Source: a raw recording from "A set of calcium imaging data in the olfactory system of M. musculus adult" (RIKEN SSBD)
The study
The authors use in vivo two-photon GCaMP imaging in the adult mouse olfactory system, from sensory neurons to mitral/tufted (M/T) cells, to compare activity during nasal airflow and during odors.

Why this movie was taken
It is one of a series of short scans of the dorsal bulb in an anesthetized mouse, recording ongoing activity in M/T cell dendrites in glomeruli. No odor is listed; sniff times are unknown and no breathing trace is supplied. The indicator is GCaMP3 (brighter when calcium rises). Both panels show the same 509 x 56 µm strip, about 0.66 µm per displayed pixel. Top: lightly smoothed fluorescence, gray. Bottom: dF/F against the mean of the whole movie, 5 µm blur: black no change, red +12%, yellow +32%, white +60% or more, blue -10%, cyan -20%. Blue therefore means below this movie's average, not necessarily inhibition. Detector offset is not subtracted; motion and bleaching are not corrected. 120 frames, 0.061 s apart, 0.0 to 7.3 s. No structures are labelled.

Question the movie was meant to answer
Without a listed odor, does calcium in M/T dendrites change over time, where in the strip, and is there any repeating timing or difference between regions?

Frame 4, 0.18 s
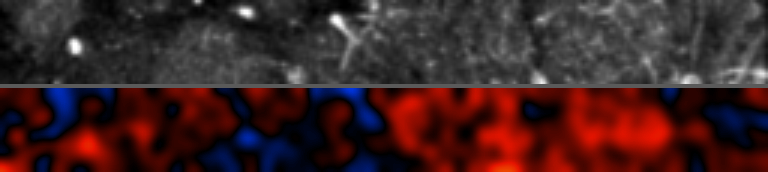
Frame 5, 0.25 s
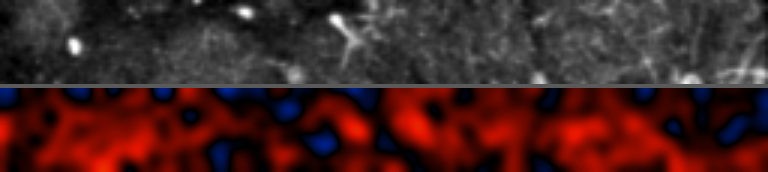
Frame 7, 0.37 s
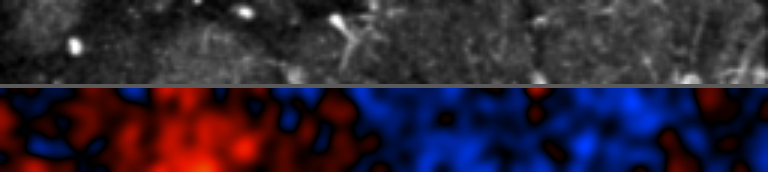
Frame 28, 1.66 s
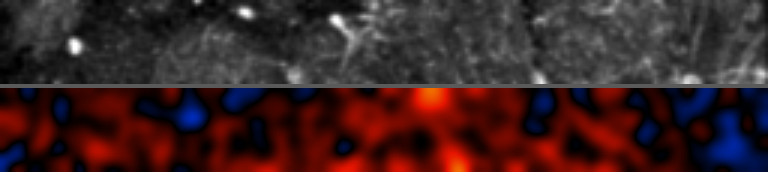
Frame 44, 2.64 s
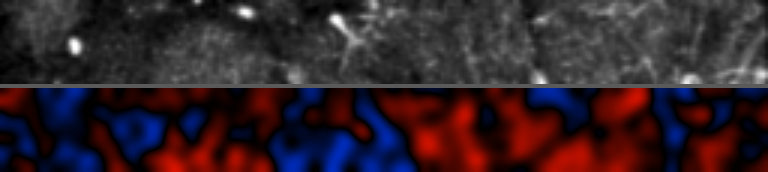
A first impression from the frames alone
Roughly 2.8 Hz ongoing rhythm confined to some neuropil patches without a listed odor. Seen: the two patches alternate above and below average throughout, while the small tuft and broad patch have no matching regular swing. The earlier measurement gave about 0.36 s per cycle. Established: anesthetized rodents breathe at 2-4 Hz and nasal airflow can drive sensory input. Inference: only some glomeruli in this strip receive or express airflow-locked drive. Patch-specific depth motion or hemodynamic change is not excluded.

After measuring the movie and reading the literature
Breathing-rate calcium rhythm in some smell-center patches
With no odor listed, parts of an anesthetized mouse's smell-processing center brighten and dim in step about 2.8 times a second, probably because each breath drives them, while some neighboring patches show no clear rhythm.

Each glomerulus of the olfactory bulb gathers input from sensory neurons of one receptor type and passes it to mitral/tufted (M/T) cells. Breathing alone is known to make bulb neurons fire rhythmically. Does this odor-free strip show such a rhythm, and is it local?

What cannot be tested comes first. There is no breathing trace, no nasal block and no calcium-insensitive channel, so breathing, airflow and freedom from depth motion are inferred.

The rhythm is real. The two neuropil patches beyond the branched dendrite brighten and dim together at 2.82 Hz throughout, 20 peaks at 0.356 +/- 0.025 s, by 5.4% and 4.0% dF/F. The other three movies show it at 2.72-2.79 Hz, with nothing at a control frequency. Over four movies, 11 of 21 regions carry it clearly.

It is selective but not confined to two patches. In the main strip 5 of 8 regions have it; the tuft, the broad patch and the right end do not pass. In tuft and broad patch a rhythm half as large as the far patch's would have been found, one of a quarter perhaps not. The dark gap between the patches and the dim end of movie 57 are modulated too, perhaps by out-of-focus light.

Motion is the main caution. The image shifts by 0.06 um at the same rate. That shift applied to a static image predicts at most 0.18% modulation, against up to 8.6% in gray, so lateral motion is not the cause. Depth motion remains possible: contrast also oscillates in the far patch, regression on motion terms halves the rhythm, and some bright structures, such as the branched dendrite, swing by 1.7%. In the strong patches, however, nearly every pixel swings the same way and in proportion to its brightness, as a calcium signal would. Weak regions lag by about 57-78 ms, but their phase is close to that of the shift, so I do not read the lag as neural.

Averaging does not create the rhythm: it is in single frames of both panels. The 5 um blur and the whole-movie baseline blur its borders and set where zero lies, and offset left in the signal lowers dF/F in dim areas.

Breath-locked activity is the best explanation (about 85%). It is not new: locked baseline signals without odor are published in glomeruli and M/T cells (PMC7378796; PMC3610170), and the record says these strips were scanned to follow single sniff cycles. The likely source, Iwata et al. 2017, I could not read. The finding is real, repeatable and ordinary.

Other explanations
1. Breath-locked motion (about 10% as main cause in the strong patches). Lateral motion is rejected as the direct cause: predicted at most 0.18%, observed up to 8.6%. Depth motion is not excluded. For: x shift at the same rate; contrast oscillation in some patches; regression removes half in far and more in weak regions (dendrite region 2.1 to 0.5%, dark strip 1.6 to 0.8%); the phase of those weak regions (66 degrees) is close to that of the x shift (52 degrees), so their lag may be motion. Bright structures are mixed: somata at x 75 and 245 change 0.4% and 0.2%, but soma 295 1.7% (SNR 2.7), branched dendrite 1.7% (SNR 5.0), soma 690 1.0% (SNR 1.9). Against: uniform sign and scaling with brightness in strong patches; tuft and broad patch lack the rhythm in the same frames. Depth motion across a uniform patch could still mimic this.
2. Hemodynamics (about 3%). Patch size and amplitude argue against; no reference channel. Sampling at 16 Hz would alias only signals above 8 Hz.
3. Detector, laser or display artefact (under 1%). It would be common to the strip; 3 of 8 regions lack it.
4. Noise (under 1%). SNR above 12, control frequency empty, 4 of 4 movies.
5. Residual room odor with each breath: same timing, different drive; cannot be separated.
6. Out-of-focus light or neuropil spill (likely for gap and other non-patch regions, inference): would spread a real signal beyond its glomerulus.

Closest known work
Nearest opened: PMC7378796 (Ackels 2020). Same: anesthetized mouse, two-photon GCaMP, breath-locked baseline activity without odor; 90.2-100% of OSN glomeruli locked depending on the test; 863 of 1,278 tufted and 315 of 1,770 mitral cells locked, so unlocked cells are also known. Differs: GCaMP6f, sniff sensor, M/T somata rather than dendritic glomeruli. Left as new: only that this is seen patch by patch in M/T dendrites here, which is a detail rather than a new kind of result.
PMC3610170 (2013; opened). Same: M/T GCaMP2 fluorescence follows respiration, including clean air in awake mice and non-responding areas; authors argue against hemodynamics and movement. Differs: whole-bulb averages, sniff recorded, slower breathing under anesthesia.
PMC8059884 (opened): inhalation-linked, glomerulus-dependent latencies on M/T tufts; mostly odor-evoked, glutamate sensor.
PMC10904487 (opened): review; background only.
Iwata 2017, probable source: not opened. Carey and Wachowiak 2011 (PMC3159407): tried, not available.

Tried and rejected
Near and far patches alternating with each other: rejected, r = 0.88 at zero lag. Strict confinement to those two: rejected, 5 of 8 regions. Broad patch in antiphase: rejected, phase unstable across thirds. Lateral motion as direct cause: rejected, at most 0.18% predicted. Motion regression: halves the rhythm, not decisive because both share one clock. Lag of dark strip and dendrite region as a neural phase difference: not kept, because its phase is close to the x shift's. Bright somata as proof against motion: weakened, only the two at x 75 and 245 of the four measured are flat. Repeated frames: none. Bleaching: mean gray 57.7 to 55.7, too slow to matter. Large lag of the leftmost patch in movie 57: 1.0% amplitude, SNR 3.4, too weak to interpret. Phase plot failed in a check and was redone in a check.

